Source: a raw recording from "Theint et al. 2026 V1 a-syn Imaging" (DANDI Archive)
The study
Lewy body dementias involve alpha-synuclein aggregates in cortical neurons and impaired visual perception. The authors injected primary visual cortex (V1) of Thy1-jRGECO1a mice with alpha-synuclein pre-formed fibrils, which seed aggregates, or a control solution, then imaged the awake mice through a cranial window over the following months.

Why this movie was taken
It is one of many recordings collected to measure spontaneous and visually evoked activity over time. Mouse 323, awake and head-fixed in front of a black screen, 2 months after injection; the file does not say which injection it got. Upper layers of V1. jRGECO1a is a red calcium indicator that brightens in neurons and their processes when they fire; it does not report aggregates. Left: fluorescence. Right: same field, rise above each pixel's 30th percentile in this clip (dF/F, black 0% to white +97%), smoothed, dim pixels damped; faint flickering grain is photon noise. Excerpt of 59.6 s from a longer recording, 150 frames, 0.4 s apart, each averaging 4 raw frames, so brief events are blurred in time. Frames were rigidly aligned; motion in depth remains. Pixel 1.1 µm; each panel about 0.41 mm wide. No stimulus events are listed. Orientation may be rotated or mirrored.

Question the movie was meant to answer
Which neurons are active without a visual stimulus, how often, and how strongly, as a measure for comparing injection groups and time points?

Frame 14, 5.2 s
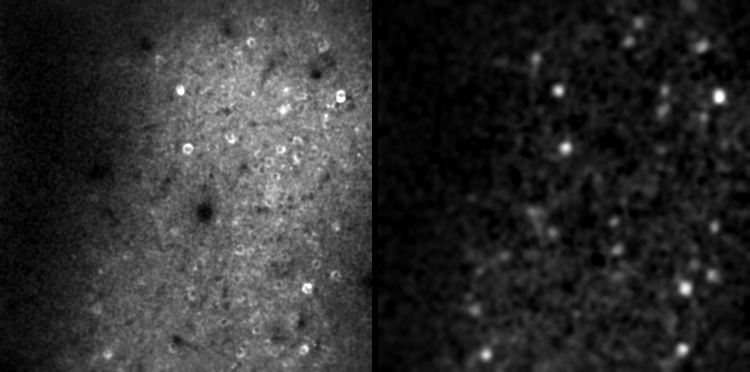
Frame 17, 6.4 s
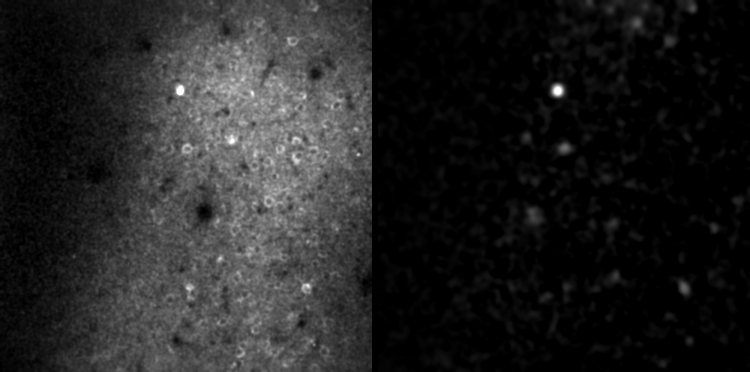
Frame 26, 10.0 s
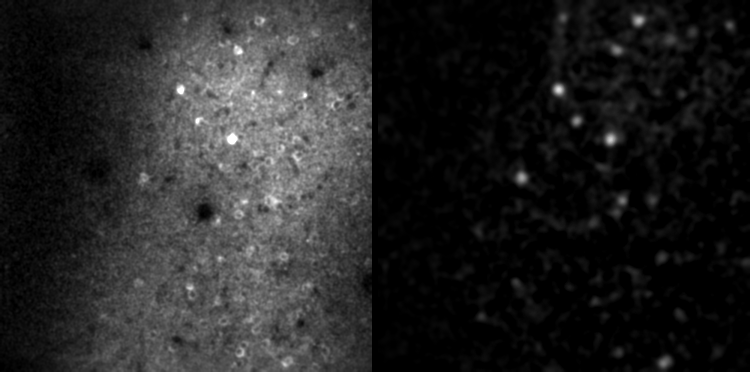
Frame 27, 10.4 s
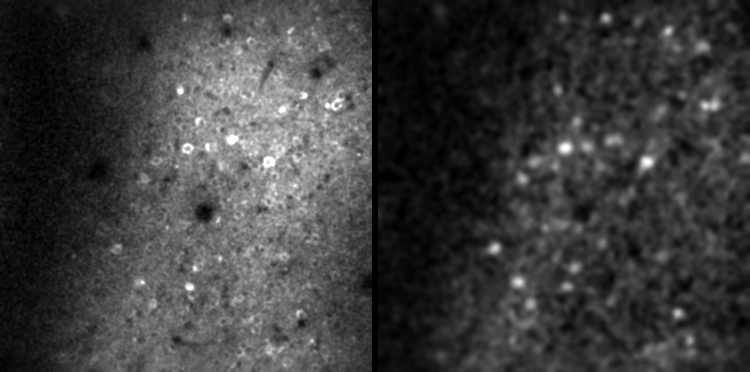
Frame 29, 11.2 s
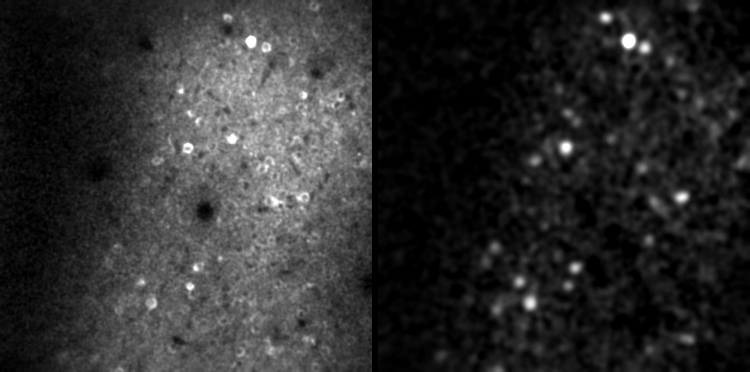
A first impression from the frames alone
A lull-active cell that looks like a dark hole at several peaks of shared drive. Frames: this cell is the only or clearest raised one at 20.8, 27.2, 38.8 and 45.6 s, and is strong at 50.8 and 54.4 s, all moments of low neuropil. On the contact sheets the same place looks darker than the raised haze around it at about 5.2, 13.6 and 59.2 s. The notes call it uncoupled (lowest correlation of 190 sites). Knowledge: out-of-focus neuropil contaminates small somata and should give them a positive coupling, so a zero signal inside a raised surround suggests a real drop. Inference: shared drive may inhibit this cell, or it may belong to a different class or layer. It is not bright in every lull (35.6 s is dark), which argues against haze removal alone. Time-shifted data reach such a correlation about one time in six, so one minute is not proof.

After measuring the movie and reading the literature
One cell brightens just after its neighbours dip
In one minute of imaging an awake mouse's visual cortex, one small bright cell out of about 170 sites brightened after 14 of 18 dips in the surrounding activity, while the "dark hole" it seemed to make at activity peaks came from how the display sets its baseline; movement in depth is not excluded.

Two tests that the claim needs are missing: a z-stack and the rest of the recording. Two others came out against part of it. The cell does not fall significantly at population peaks (266 vs 272±11, p=0.26; one frame later p=0.07), and the depth test does not clear it.

What remains is narrower than the proposal. A small solid cell below the round vessel brightened after 14 of 18 dips in surrounding activity, where 31% was expected. Of its 22 transients, 13 fall near those moments, against 7.9 by chance, so 9 do not. Its signal is low one frame after the field is high (r=-0.43). Counting selection among 168 sites and three lags, circular shifts give 0 of 116 and the stricter phase randomisation gives p=0.008. The effect is absent statistically in the first third (p=0.20) and clear in the other two. The first reader's modest chance level is reproduced at zero lag, p=0.14.

The dark hole is a display effect. The panel divides by a 30th percentile of 237, whereas this busy cell's 5th percentile is 197; ordinary rest is clipped to black. In raw images the soma exceeds its surround at all three cited times, and only 1 of 19 peak values lies below its 5th percentile. Similar holes appear at 69-86 of 153-170 sites in 6 of 6 movies.

Depth motion is the main rival for the lagged relation. Background texture within 70 px varies with the cell even after the field is removed (p=0.007), yet 14 of 30 other large-amplitude cells show this more strongly, so it is not special to this cell. Holding a texture index fixed lowers r from -0.43 to -0.25, although that index follows the field itself (r=0.74). Fast rises and slower falls favour calcium. Averaging, alignment and the short excerpt limit timing and sample; depth motion survives alignment.

The relation was found in 1 of 6 movies. In the two later recordings of this mouse the field was not recognised, so the cell itself was not retested.

Seen: timing against dips, in one cell. Untested: its class, whether inhibition is involved, arousal, injection group. The source paper could not be opened. The nearest opened paper describes V1 Sst-Chodl cells active in low-arousal states (PMC13645642); uncoupled soloists are also known. Only the timing in one unidentified cell is left as new, and its interest is low until it is repeated.

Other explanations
1. Display baseline and clipping: about 97% for the dark hole. Does not touch the raw lagged relation, which uses no dF/F.
2. Depth motion, about 20% as main cause. For: small solid profile; background texture differs with the field (3.94 vs 2.99±0.08) and, within 70 px, with the cell (z=4.5), still z=2.7, p=0.007 after the field is regressed out; contrast of dark structures r=-0.25, p=0.015; given a held-out texture index the lagged r falls from -0.43 to -0.25, and with landmark and similarity terms the zero-lag r falls to about 0. Against: these indices also carry neuropil activity (index-field r=0.74); 30 other large-amplitude cells show the same texture link, 14 of 30 more strongly after field removal; whole-field sorting by the cell gives p=0.16; fast rise, slower fall.
3. Independent near-regular firing aligned by chance in a short clip, about 20%. For: intervals often 1.6-2.8 s; first third not significant. Against: p=0.008 with selection; unshifted field traces from 5 other movies give -0.11 to 0.07 against this cell, and 0 of 150 shifted ones reach -0.43.
4. Active inhibition by shared drive, about 5%, within the best explanation: no significant fall at peaks.
5. Interneuron of a low-arousal class, about 10%, within the best explanation: no marker, and expression of the indicator in such cells was not established.

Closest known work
Nearest opened: PMC13645642 (passages). V1 Sst-Chodl cells, two-photon in head-fixed mice, active in low-arousal states and suppressed in movement; activity rises before DOWN states. Same: sparse V1 cells active against high drive. Differs: identified class, measured arousal and LFP; here the rise follows the dip and the class is unknown.
PMC6557841 (opened in passages): uncoupled subtype-I SST "soloists" in superficial mouse V1, whole-cell data under anaesthesia. Differs: uncoupled, not opposite in phase.
PMC13171287 (opened in passages): soloist-chorister continuum, macaque V1/V4 spikes.
PMC11934222 (opened in passages): minority of anticorrelated pairs, rat frontal cortex, nonREM sleep.
Not open: Valero 2021 on DOWN-state-active interneurons (PMC9662703); Okun 2015 (PMC4449271).
Left as new: only the timing, a rise after 14 of 18 dips, in one unidentified cell.

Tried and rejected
Rejected: dark hole as a fall below rest; fading after peaks as an established fact.
My earlier statement that sorting by the cell shows no texture change held only for the whole field (p=0.16); locally it is significant, so depth is raised, not dismissed.
Zero-lag test: p=0.14 raw; p=0.03 after neuropil subtraction, which can create negative values.
In-plane residual shift: at most 0.4 px, p=0.53 and 0.10.
Sensitivity at zero lag: added suppression of 20 units per field SD found in 80% of simulations, 40 units in all.
Processing: averaging 4 raw frames blurs the lag to 0.4 s; rigid alignment leaves depth motion; the 60-s excerpt limits the sample; top-coded contrast affects few frames (4 above 390 units) and only lowers peaks. The dF/F baseline did produce the hole. None of these steps is known to give one site an opposite phase, but depth motion in the raw data could.

